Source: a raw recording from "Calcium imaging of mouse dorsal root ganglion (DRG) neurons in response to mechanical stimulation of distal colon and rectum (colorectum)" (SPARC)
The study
The authors remove the mouse colorectum with its spinal nerves and T12 to S1 ganglia, keep it in 32–34°C Krebs solution, stimulate the colorectum mechanically and then chemically, and map which sensory neurons respond and where they lie.

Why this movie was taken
It is one of many routine recordings, made to survey colorectal neurons ganglion by ganglion; it was not chosen for what it shows and may be uneventful. It films a live T12 ganglion, still connected to the colorectum, from mouse 20200827 (zymosan group; sex and age not given). VGLUT2 sensory neurons express the calcium sensor GCaMP6f (brighter when calcium rises). The stimulus, read from the file name, is probably graded distension (15 to 60 mmHg); onset times are not recorded. Only a small share of a ganglion's neurons serve the colon. Left: widefield fluorescence, reduced in size. Right: the same field aligned, each spot's rise over baseline relative to its surroundings (black none, white 6%), lightly smoothed; it hides field-wide changes, and movement, focus shifts or debris can light it up. Rings or crescents there are probably dust. The 175 frames are one in 7 of 1225, so brief events can be missed. No time stamps or scale; complete recordings last about 30 to 35 s.

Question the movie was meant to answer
Do any neurons in this ganglion change their calcium signal during the recording, and if so which, when and how?

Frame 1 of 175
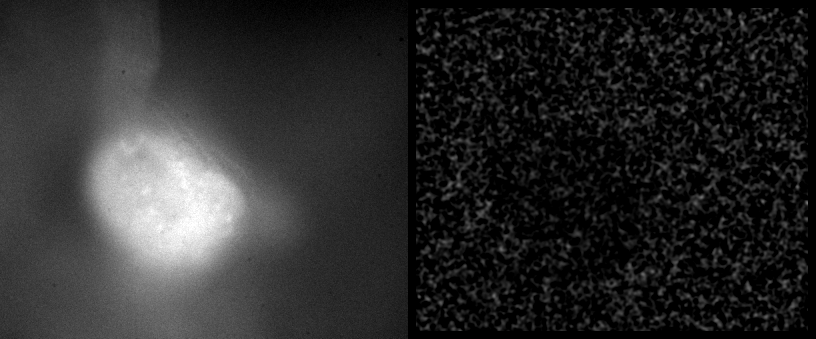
This T12 ganglion houses the cell bodies of sensory neurons that link the body to the spinal cord, and it shows as a bright, rounded mass with a paler nerve or root leaving one end and a fainter stump, probably more nerve, at the other. Each neuron sends one branch to the periphery and one to the cord. In the few that serve the colon, stretch of the gut wall should open mechanically gated channels in the endings, and spikes travelling up the axon then invade the soma, where voltage-gated channels admit calcium. GCaMP6f binds that calcium and brightens within a fraction of a second, then dims more slowly as pumps clear it. Distension, if the file name is read correctly, asks which somata are recruited; zymosan, an inflammatory irritant, can sensitise such afferents in other studies.

For now the ganglion appears at rest. Its glow is the summed resting GCaMP6f signal of many VGLUT2 neurons, with slightly brighter grains that are probably individual somata holding more sensor or more resting calcium. The change map shows only fine speckle, weaker over the bright ganglion than over the dim surround, as expected from camera noise, and no soma-sized spot stands out.

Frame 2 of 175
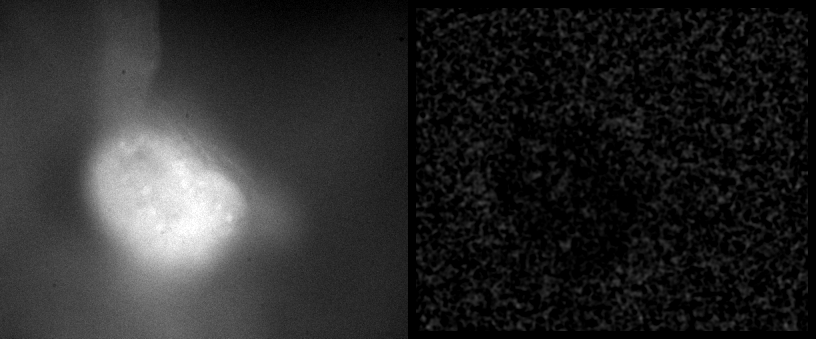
The ganglion's neurons remain at rest, with no soma showing a calcium rise that can be told from noise. The speckle in the change map weakens across the whole field, including the cell-free surround where no neuron could cause it, so the drop reflects the camera or processing rather than calcium being cleared. A few faint flecks over the ganglion are no stronger than the speckle outside it, and none has the compact, rounded shape expected of a filling soma.

A faint blurry patch lies just outside the ganglion, along the connective-tissue sheath beside the nerve. No cell bodies are expected there, so it is weak evidence for a firing neuron. Either the colon has not yet been stretched or, if it has, no neuron in view has fired enough to load its soma with detectable calcium; with onset unrecorded, these frames cannot separate the two.

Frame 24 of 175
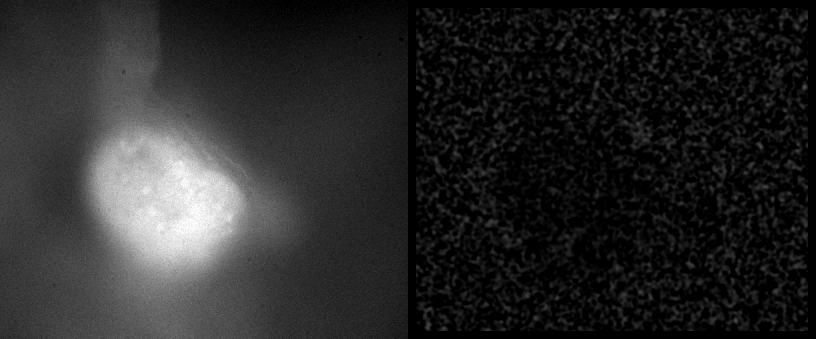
The ganglion's neurons stay quiet through this stretch, about 4 s if the recording has the usual length. No soma abruptly brightens and then fades. One soma-sized spot near the margin away from the nerve is slightly bright from the start, with no onset in view. Slow focus drift or bleaching could explain it, though recovery from firing before the movie began cannot be excluded. A burst should load an in-focus soma for several sampled frames, and in related recordings even one spike usually raises GCaMP6f by more than 3% and takes 1 to 2 s to clear [PMC6513768]. A response of that size in a neuron in focus is therefore unlikely here, while one of 1 to 2%, or from a cell deep in the glow, could escape.

The patch on the sheath beside the nerve persists throughout, about 2% above its later level. A patch this steady, without a sharp onset or decay and outside the cell-body mass, is more probably loose material or shifting tissue than a neuron firing. The colon may still be unstretched, or its afferents here may be below threshold.

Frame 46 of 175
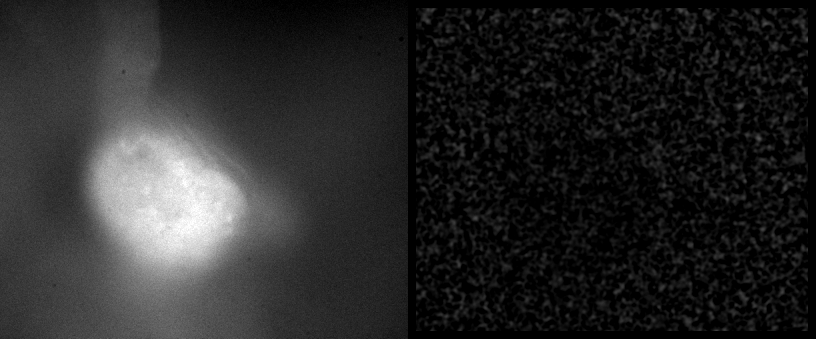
The ganglion's neurons remain at their resting calcium level, with no soma showing a rise that stands out from the noise. This adds about 4 s, if the recording has the usual length, so roughly the first quarter has passed without a detectable response. The grains thought to be individual somata keep their places and contrast. The small spot near the far margin is fading very gradually, over many seconds; that is slower than GCaMP6f usually clears after a spike, so slow drift or bleaching is likelier.

The patch on the sheath now moves. It fades where it had sat and, from about frame 36, reappears farther along the ganglion's edge toward the stump. A firing soma cannot travel, so this is probably material drifting along the sheath, or the sheath itself sliding.

The quiet could mean that distension has not begun, that pressure is still below threshold, or that few colon-serving neurons lie in focus here.

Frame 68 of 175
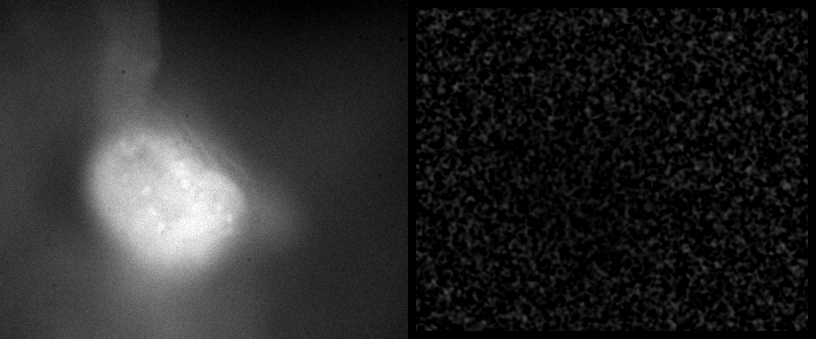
The ganglion's neurons stay at rest for about another 4 s, taking the quiet period to nearly 40% of the recording. No soma lifts out of the noise in the change map, and the flecks over the ganglion differ from one sampled frame to the next, whereas calcium in a soma that had fired a burst should linger across several of them. The grains that are probably individual somata hold their places and contrast.

The patch that slid along the sheath is lost by about frame 53 and does not return in this stretch. Its travel and slow loss fit drifting material far better than a calcium transient.

Sparse recruitment would not be surprising. In tracing studies in mice the distal colon draws most of its sensory neurons from L6 and only a few scattered cells from T10 to T12, while T12 supplies more of the proximal colon [PMC11263295]. The silence cannot yet be read as insensitivity to stretch, because the pressure reached so far is unknown.

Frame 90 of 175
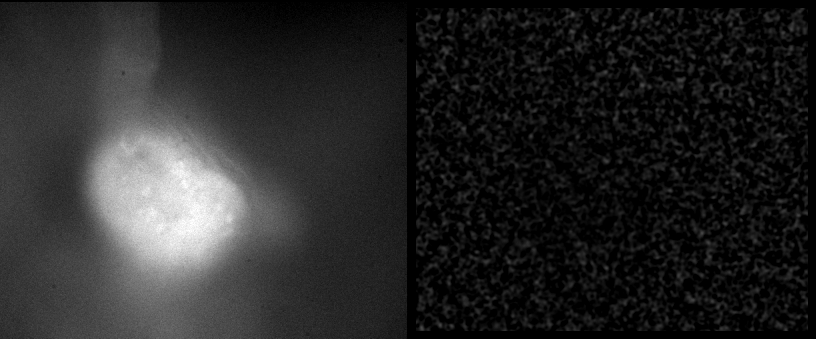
A broad patch inside the ganglion, near its margin away from the nerve, now brightens faintly. It begins to lift at about frames 73 to 80, and its average stays raised to frame 90 despite dips in single frames. The gain is only about 0.7% over its surroundings, and the patch is two to three somata wide. It could be a firing neuron blurred because it lies out of focus, but the rise takes over a second, slower than a single GCaMP6f transient, and would need repeated spikes.

Movement is a serious alternative. From about frame 73 the ganglion starts to jitter, by a small fraction of a soma between sampled frames. The colon moving or being stretched could tug the nerve this way, as could flow in the bath. The patch does not follow the jitter frame by frame, which weakens that reading without removing it.

No compact soma in focus brightens and fades, just over halfway through the recording. The region over the stump, probably nerve, begins a very slight rise after about frame 86.

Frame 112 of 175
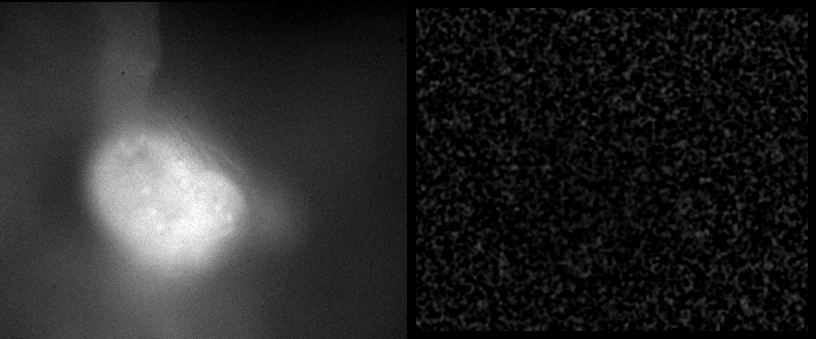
The faint patch near the ganglion's far margin stays raised through most of this stretch, clearest around frames 93 to 96, so it has lasted some 5 to 6 s. A blurred neuron firing repeatedly could hold its calcium up this long, but so could a lasting shift of tissue, and the signal is below 1%. The jitter eases after about frame 98 while the patch remains, which counts modestly against jitter as its cause.

Over the stump beyond the ganglion, which is probably nerve, a second patch builds from about frame 106 to roughly 1% by frames 109 to 113. It is wider than any soma and near the noise in single frames, so its source cannot yet be named.

No compact soma in focus fires detectably, nearly two thirds of the way through. In other studies inflammation can make some sensory neurons fire without a stimulus, yet no neuron in focus here shows sustained firing, despite the zymosan grouping.

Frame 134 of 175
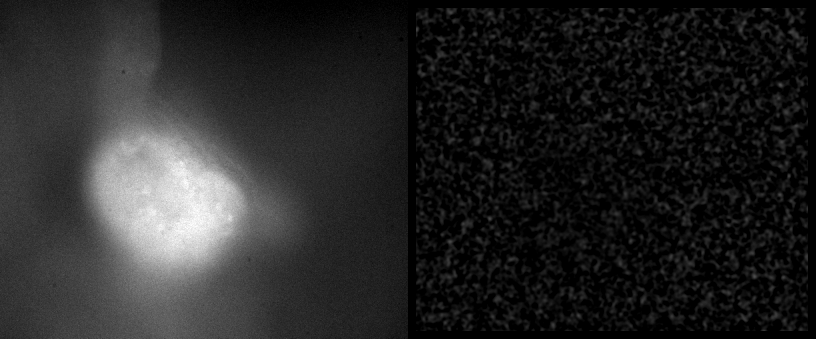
A source at the stump, probably within the nerve, brightens and then recovers as calcium does when a neuron fires. After a dip near frame 115 it jumps at 117, peaks around frames 120 to 124 at roughly 2% over its surroundings, and has lost most of that by frames 131 to 134, about 1.5 s later. GCaMP6f in these somata usually recovers in 1 to 2 s [PMC6513768].

The patch is round, several somata wide and centred where the rise began. The stump itself is a smooth glow, so a sideways shift should brighten one flank and darken the other. A round rise is what a small source well out of focus would give, probably a soma or a cluster of axons. Movement in depth, or a blurred particle, remains possible.

The fainter patch near the ganglion's far margin subsides over this stretch. No compact soma in focus responds, just over three quarters of the way through, so any activity driven by distension so far is in cells outside the focal plane.

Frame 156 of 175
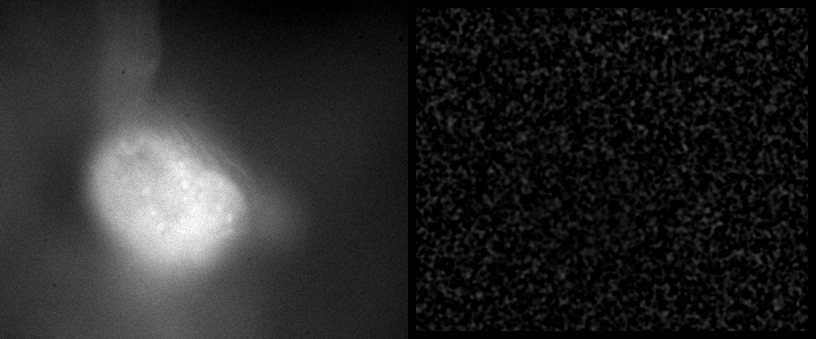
The source over the stump brightens again, in the same place. It is lowest near frames 139 and 140, climbs within about a second to roughly 1.7% by frames 144 to 147, dips at 149 and 150, and is raised again from 151 to the end of this stretch. Its centre stays within about a tenth of its own width between episodes, unlike the early patch that slid along the sheath. Repeated rises at one fixed spot are what a neuron firing in bursts would give if blurred by lying out of focus.

The source could be one soma displaced into the nerve, or a bundle of active axons; without an outline in focus the two cannot be told apart. Repeated slight movement in depth of some bright structure would also fit, though the ganglion's grains and sheath show no matching change.

In-focus somata remain quiet, nearly 90% of the way through. If distension was under way by now, they were probably not strongly driven by it.

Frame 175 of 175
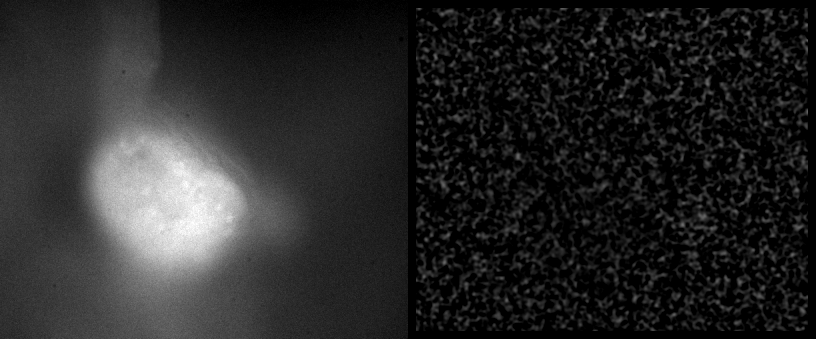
The source over the stump reaches its strongest level in these last seconds. It rises again at about frame 163, stands near 2.5% over its surroundings at frames 164 to 169, eases at 170 to 172, and is still raised when the recording ends. At its clearest it is an evenly filled round disc about four somata wide with a fairly abrupt edge, as a small bright source far out of focus would appear. Its width and centre hold steady, so a neuron or axon bundle with rising calcium is the likeliest source, at moderate confidence. Later, larger episodes would fit stronger firing at higher pressure, but that is a guess because stimulus timing is unrecorded.

No soma in focus shows a rise and decay. The speckle strengthens across the whole field at frame 175, including outside the ganglion, much as it began at frame 1, so this is probably a smoothing effect at the ends of the recording rather than firing.

For this T12 ganglion, then, the in-focus neurons gave no clear response, while one out-of-focus source at the stump probably did.

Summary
This T12 ganglion holds the cell bodies of sensory neurons, a few of which should serve the colon. Stretch of the gut wall should make their endings fire. Spikes reaching the soma would admit calcium, and GCaMP6f would brighten quickly and fade more slowly.

Over the movie, roughly 30 to 35 s if it has the usual length, no soma in focus gave a clear transient, and the grains that are probably somata kept their places. Three diffuse signals came from elsewhere. A patch on the sheath beside the nerve, present from the start, slid along the ganglion's edge from about frame 36 and was gone by about frame 53 (9 to 11 s); its travel marks it as drifting material or moving tissue. A faint, broad patch near the ganglion's far margin rose from about frames 73 to 80 (13 to 16 s) by about 0.7%, stayed up past frame 110 and then subsided. Over the stump, probably nerve, a round patch fixed in place rose from about frame 106 (18 to 21 s), peaked at frames 120 to 124, 144 to 147 and 164 to 169, and was still raised at the end. It reached roughly 2 to 2.5% over its surroundings and fell back in about 1.5 s after its first main peak.

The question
No in-focus neuron changed its calcium detectably, but one out-of-focus source at the stump probably did, in repeated episodes over the last 40% of the movie. Its round, evenly filled disc about four somata wide, constant centre and second-scale recovery fit a blurred soma or axon bundle better than sideways movement. Movement in depth or a blurred particle is not excluded, and part of the slow upward trend may come from bleaching of the surroundings. The margin patch is a weaker candidate, because it is under 1% and starts as the ganglion begins to jitter.

The limits matter. An in-focus flash of about 3% lasting a second should have shown, one of 1 to 2% might not, and field-wide changes are hidden. Because stimulus onset is unknown, the timing cannot be tied to pressure, and the quiet somata cannot be called insensitive to distension. Few responders would be expected: in tracing studies only scattered T10 to T12 neurons reach the distal colon [PMC11263295].

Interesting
1. The stump source may be a neuron or axons active during distension. Its episodes grow late in the movie, as they might if pressure were stepped up; an earlier study used 5 s steps from 15 to 60 mmHg in 27 s recordings [PMC6513768]. Confidence is moderate that it is calcium and low that it is driven by pressure. Refocusing on the stump, logging pressure with the frames and then blocking conduction with lidocaine or tetrodotoxin would test this.

2. In a companion recording of the same ganglion (20200827_T12_Lyr1_2), one soma-sized spot flashes about 2% three times, each lasting a second or two, while the stump shows only a weak drift. If these are two planes of one ganglion, as the names suggest, a different candidate stands out in each, so one plane may undercount them. Repeating the same stimulus at several depths would show whether the same cells answer each time.

3. No sustained spontaneous firing appeared in focus, despite the zymosan grouping. Sensitisation may be confined to the endings and need a stimulus to show, or may involve few T12 neurons. Confidence is low from one short recording, and it is unknown whether any of the activity was spontaneous. Longer unstimulated recordings from zymosan and saline mice, followed by graded distension, would test it.

